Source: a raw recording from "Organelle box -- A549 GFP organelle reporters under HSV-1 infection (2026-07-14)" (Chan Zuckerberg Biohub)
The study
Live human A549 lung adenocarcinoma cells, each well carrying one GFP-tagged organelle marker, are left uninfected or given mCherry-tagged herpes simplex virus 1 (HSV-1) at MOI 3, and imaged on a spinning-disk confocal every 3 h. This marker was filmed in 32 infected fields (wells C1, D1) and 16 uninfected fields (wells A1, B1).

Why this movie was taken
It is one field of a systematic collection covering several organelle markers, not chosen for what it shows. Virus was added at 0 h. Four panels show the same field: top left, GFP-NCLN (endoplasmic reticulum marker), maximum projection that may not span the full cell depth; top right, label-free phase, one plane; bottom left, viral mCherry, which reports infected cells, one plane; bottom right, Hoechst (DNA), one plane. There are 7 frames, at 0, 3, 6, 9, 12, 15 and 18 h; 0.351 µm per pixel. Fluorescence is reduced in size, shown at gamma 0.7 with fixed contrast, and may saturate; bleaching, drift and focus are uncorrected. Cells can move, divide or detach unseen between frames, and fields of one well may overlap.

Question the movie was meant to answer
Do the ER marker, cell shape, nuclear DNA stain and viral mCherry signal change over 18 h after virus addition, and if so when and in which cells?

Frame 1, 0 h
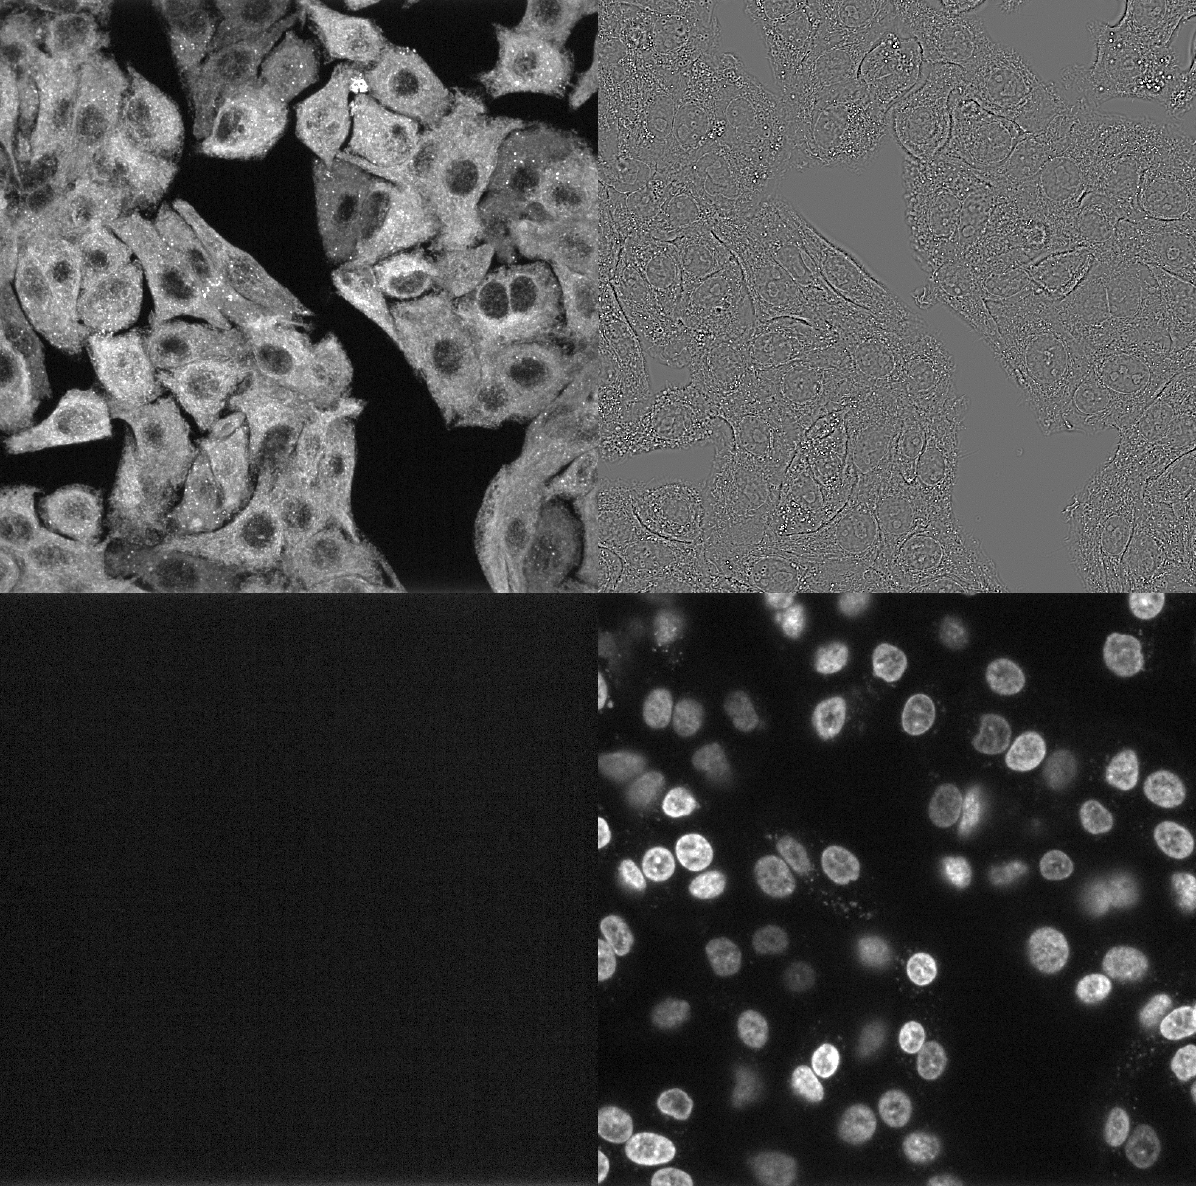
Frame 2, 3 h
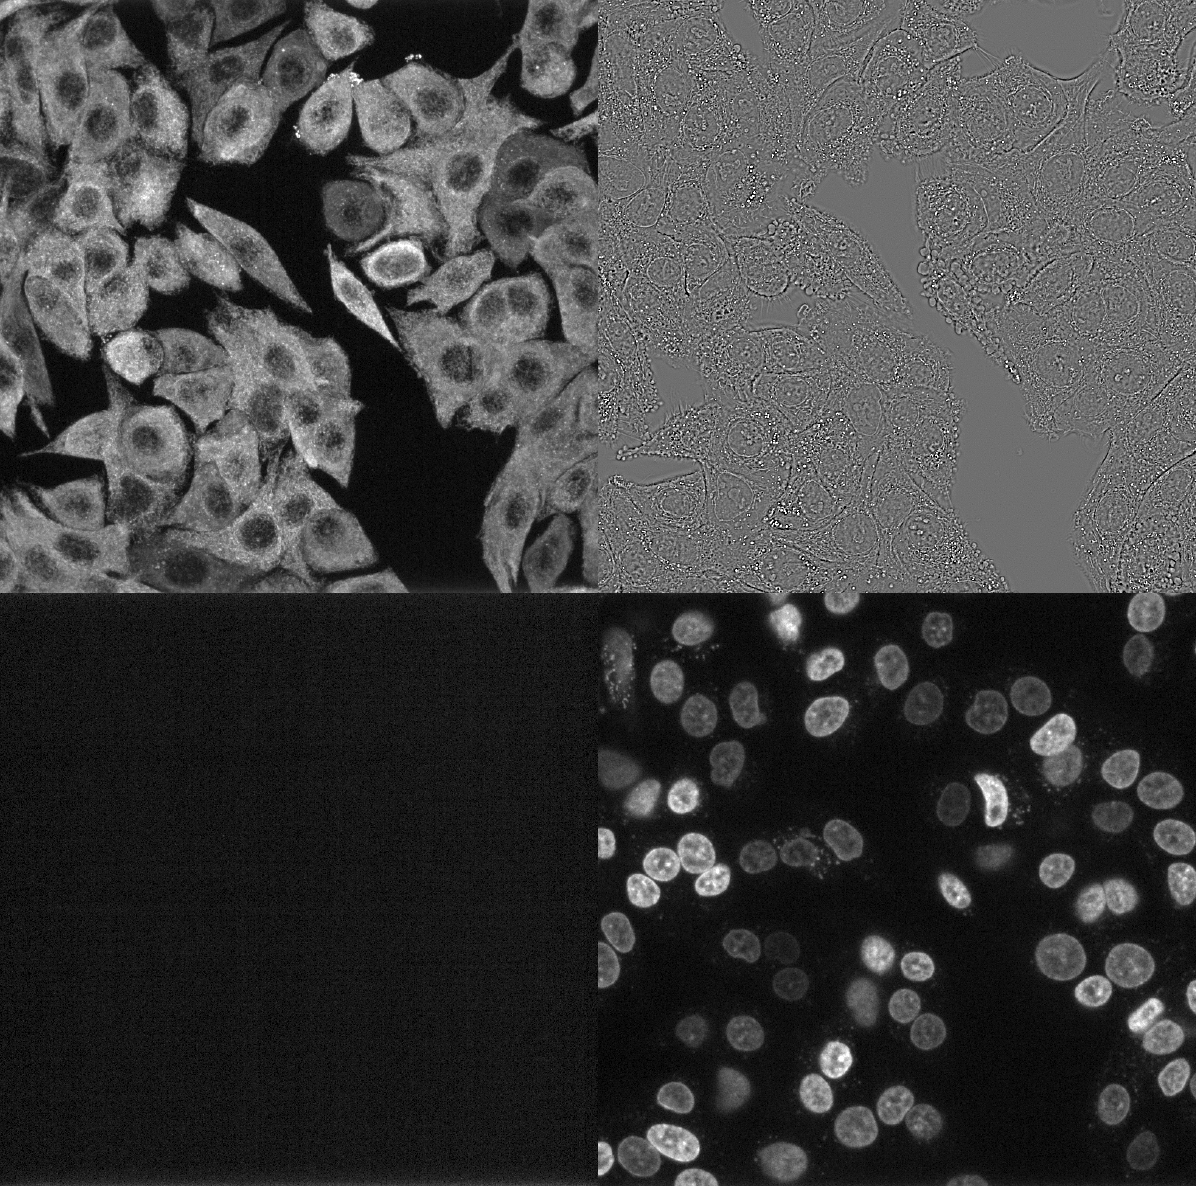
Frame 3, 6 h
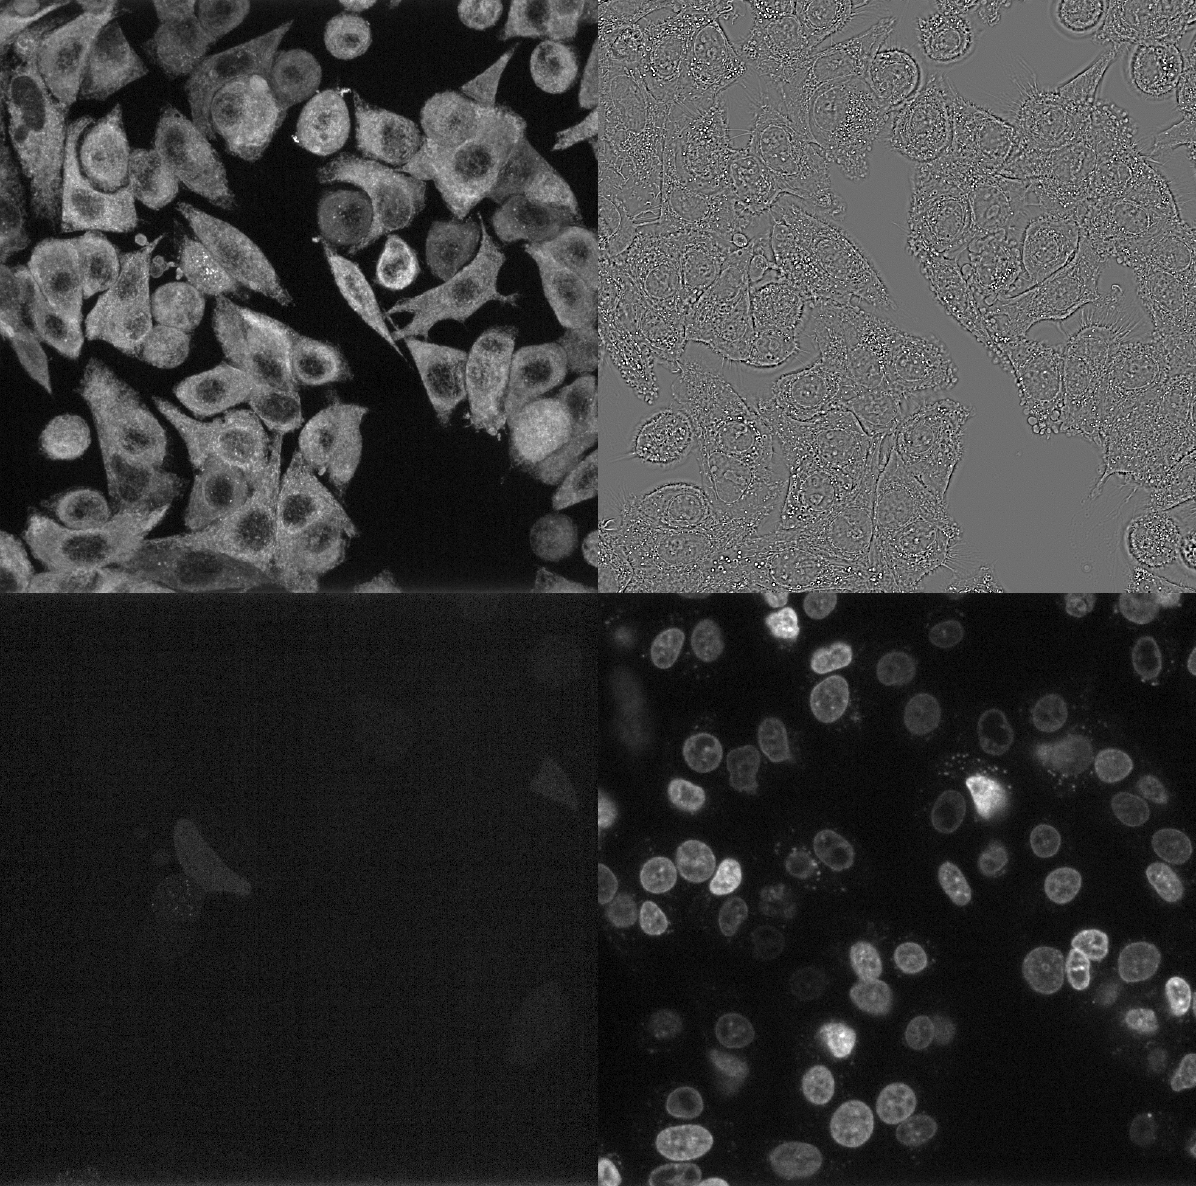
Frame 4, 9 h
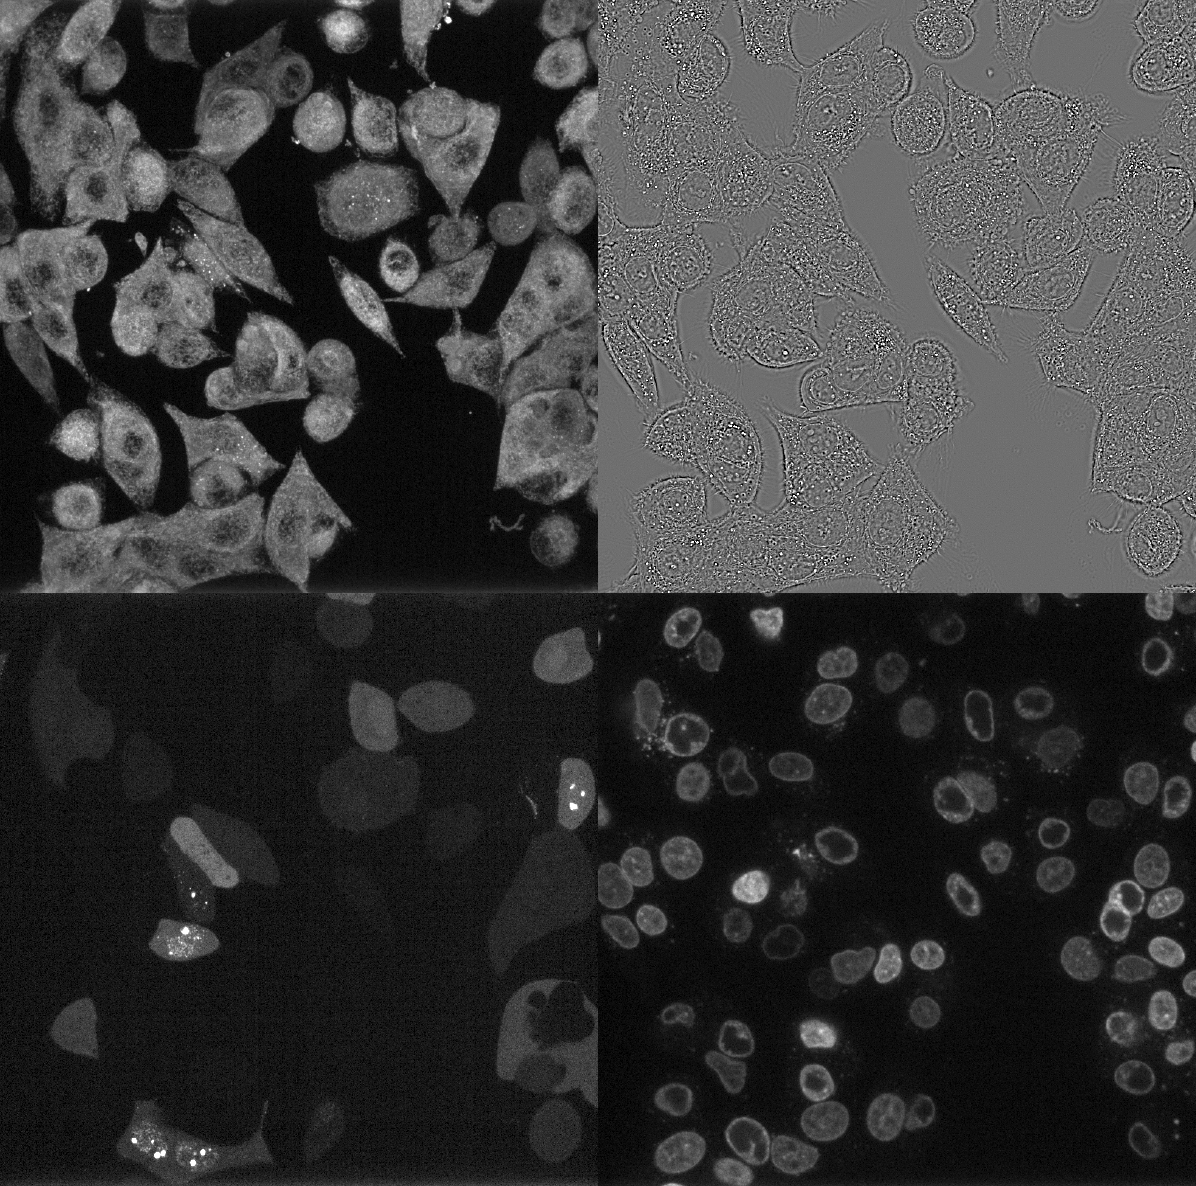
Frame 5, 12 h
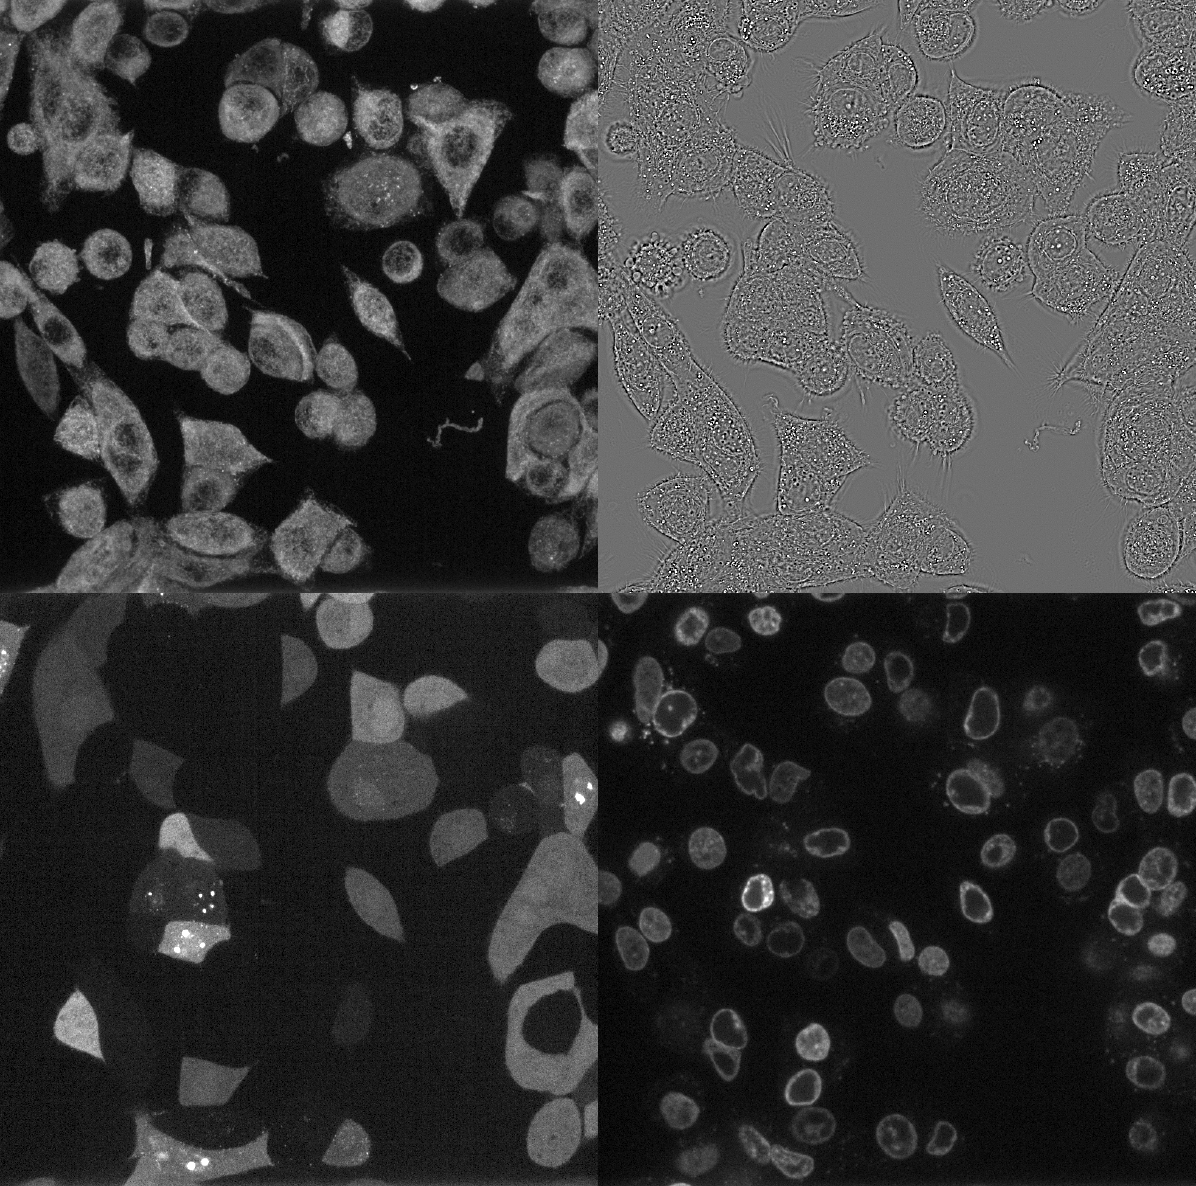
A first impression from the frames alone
Nicalin signal falls to about a third while fine ER texture is retained. Seen: the ER marker dims steadily but stays finely textured, without gross fragmentation. The notes report that total signal falls to about a third, while uninfected fields end near their starting totals, which argues against bleaching alone. Established: HSV-1 degrades host mRNA, but the speed of loss of an existing membrane protein depends on its turnover. Inference: the translocon-associated protein could be lost by shutoff plus normal turnover or by selective degradation, with the membrane system itself left in place. Cell loss and tall rounded cells leaving the projection could account for part of it.

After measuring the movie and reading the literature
Infected cells gradually dim a tagged ER protein
In wells given herpes virus, the glow of one fluorescent ER protein fell over the filmed hours in 64 of 65 followed cells to below the uninfected median (medians 0.43 and 0.71 of the start), so it is a real but smaller effect than the quoted fall to a third, which also counts cells shrinking in outline and dimming that happens without virus.

The tests that would settle the cause (3D stacks, other GFP markers, blots, inhibitors, a vhs-null virus) could not be run. What follows is a fluorescence result; mechanism is inferred.

Nicalin (NCLN) is a resident ER membrane protein of the multipass translocon. In A549 cells carrying NCLN-GFP, the field total does fall to 0.34 by 18 h after HSV-1. That is not a measure of protein. Nuclei stay at 75 while projected area per nucleus falls by a third: cells contract and round. The control argument was also incomplete: uninfected totals end at 0.93-1.13 because cells divide; per nucleus they fall to 0.68-0.78.

Per cell, an effect remains. In four infected fields, 64 of 65 tracked cells end below the control median, and 46 of 65 below the dimmest control cell (medians 0.43 and 0.71). This comes from two infected and two uninfected wells. Relative to controls, field medians imply a loss of about a quarter to nearly a half. In well C1 the gap is small at 3 h (0.75 against 0.88) and clear at 6 h (0.62 against 0.83), when at most 9% of cells show mCherry. All 18 tracked cells still reporter-negative at the end dim below 0.70. At MOI 3 most are probably infected (inference); a secreted effect is not excluded.

Could the projection have produced it? For the field total, in part yes. For the per-cell fall, partly: ER spreads over the nucleus as cells round, and over-nucleus signal alone separates poorly (0.82 in D1_4). Taking the brighter of ring and nucleus, infected fields still end at 0.43-0.59 and controls at 0.70-0.72; all 7 infected cells flat at both ends dim. Seven is few, and tall cells beyond the projected depth remain untested.

Fine texture is retained only in the sense that local contrast relative to mean is unchanged. Sampling cannot show that tubules are intact, and some late cells show clumps or strands.

The simplest account is that shutoff stops replacement while turnover and bleaching continue. If synthesis stopped at once, a half-time near 13 h is enough, without special degradation. Bleached but unreplaced GFP and lost protein look identical here. Stronger mCherry does not go with lower GFP.

There is no source paper. The nearest paper opened, PMC7539533, found 496 of almost 7,000 host proteins falling over twofold in HSV-1; NCLN in its tables was not readable. What is left as new is one tagged ER protein followed per cell: real, repeatable in these fields, and expected in kind.

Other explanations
1. Shared bleaching, growth dilution or illumination change: shown to matter (61 control cells, median 0.71) but 46 of 65 infected cells end below every control cell. As sole cause under 5%. Unreplaced bleached GFP is part of the best explanation and cannot be separated from protein loss.
2. Geometry: rounding, smaller footprint, tall cells beyond the projected depth, scattering. Shown for field totals (area per nucleus 0.66). For: over-nucleus signal alone barely differs from controls in some fields (tracked 0.56, 0.44, 0.60, 0.82 infected versus 0.63, 0.54, 0.70), so ER is redistributed over the nucleus. Against: the brighter-of-two measure still separates (0.43-0.59 versus 0.70-0.72) and 7 of 7 flat tracked cells dim. As main cause of the intensity fall about 17%.
3. Virus-directed degradation of NCLN or its complex: not excluded, not indicated. About 9%.
4. Dimmer GFP or diluted ER without protein loss (pH, ER swelling): not testable without stacks. About 8%.
5. Loss or exchange of bright cells: against, stable nuclei count and tracked cells fall. Under 2%.

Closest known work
Nearest: PMC7539533 (opened): time-course proteomics of HSV-1 in HaCaT; 496 of almost 7,000 human proteins fall more than 2-fold, mostly late, in line with host shutoff; the largest falls are put down to targeted degradation. Same: host protein decline to 18 h. Differs: bulk mass spectrometry, keratinocytes; NCLN not in the text found, though its value may be in Table S1, which I could not read. What is left as new: only the per-cell time course of one tagged ER protein, NCLN, in live A549 cells.
PMC6070287 (opened): single-cell translation shutoff before viral markers accumulate, then recovery. Measures synthesis, not a resident ER protein.
PMC7273502 (opened): ARPE-19 proteome to 12 h; 33 significantly changed host proteins; no NCLN in passages returned.
PMC6930547 (opened): HEK293T subcellular proteome; no text match for NCLN, SEC61 or endoplasmic reticulum.
PMC9366835 (opened): organelle-contact proteins; HSV-1 changes milder than HCMV; no NCLN in passages returned.
PMC7925104 (not opened, abstract): RNA-level shutoff.
PMC7505659 (not opened, abstract): nicalin in the multipass translocon; no virus.

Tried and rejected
Measurements that went against the reading or weakened it:
- Controls dim too: 28 of 61 tracked control cells end below 0.70.
- Over-nucleus signal in D1_4 falls only to 0.82, less than in any control (0.54-0.70).
- Few infected cells are flat at both ends: 7 of 65. The larger flat-cell comparison in a check (51 cells flat at the end, 0.38-0.50 of the 0 h flat cells; controls 0.70) compares different cells.
- p98 signal in D1 nearly matches controls (0.63, 0.70 versus 0.70-0.73), perhaps raised by bright remnants; p90 and p95 still differ (0.46-0.65 versus 0.70-0.72).
- No "more mCherry, less GFP" relation; correlations are weakly positive.
- Tighter linking leaves few tracks: at 12 px 13 infected and 17 control cells, with C1_11 only 2 cells (0.56); at 16 px medians are 0.34-0.46 versus 0.67-0.82.
Rejected: field total as protein amount; thresholded nuclei count, replaced by watershed; hand boxes on a triangular cell that hit background. D1 has 6 frames and the missing time is not stated, so it is used for endpoints only. Tracking is automatic, unchecked by hand, and favours cells that moved little (65 of about 245 starting infected nuclei).

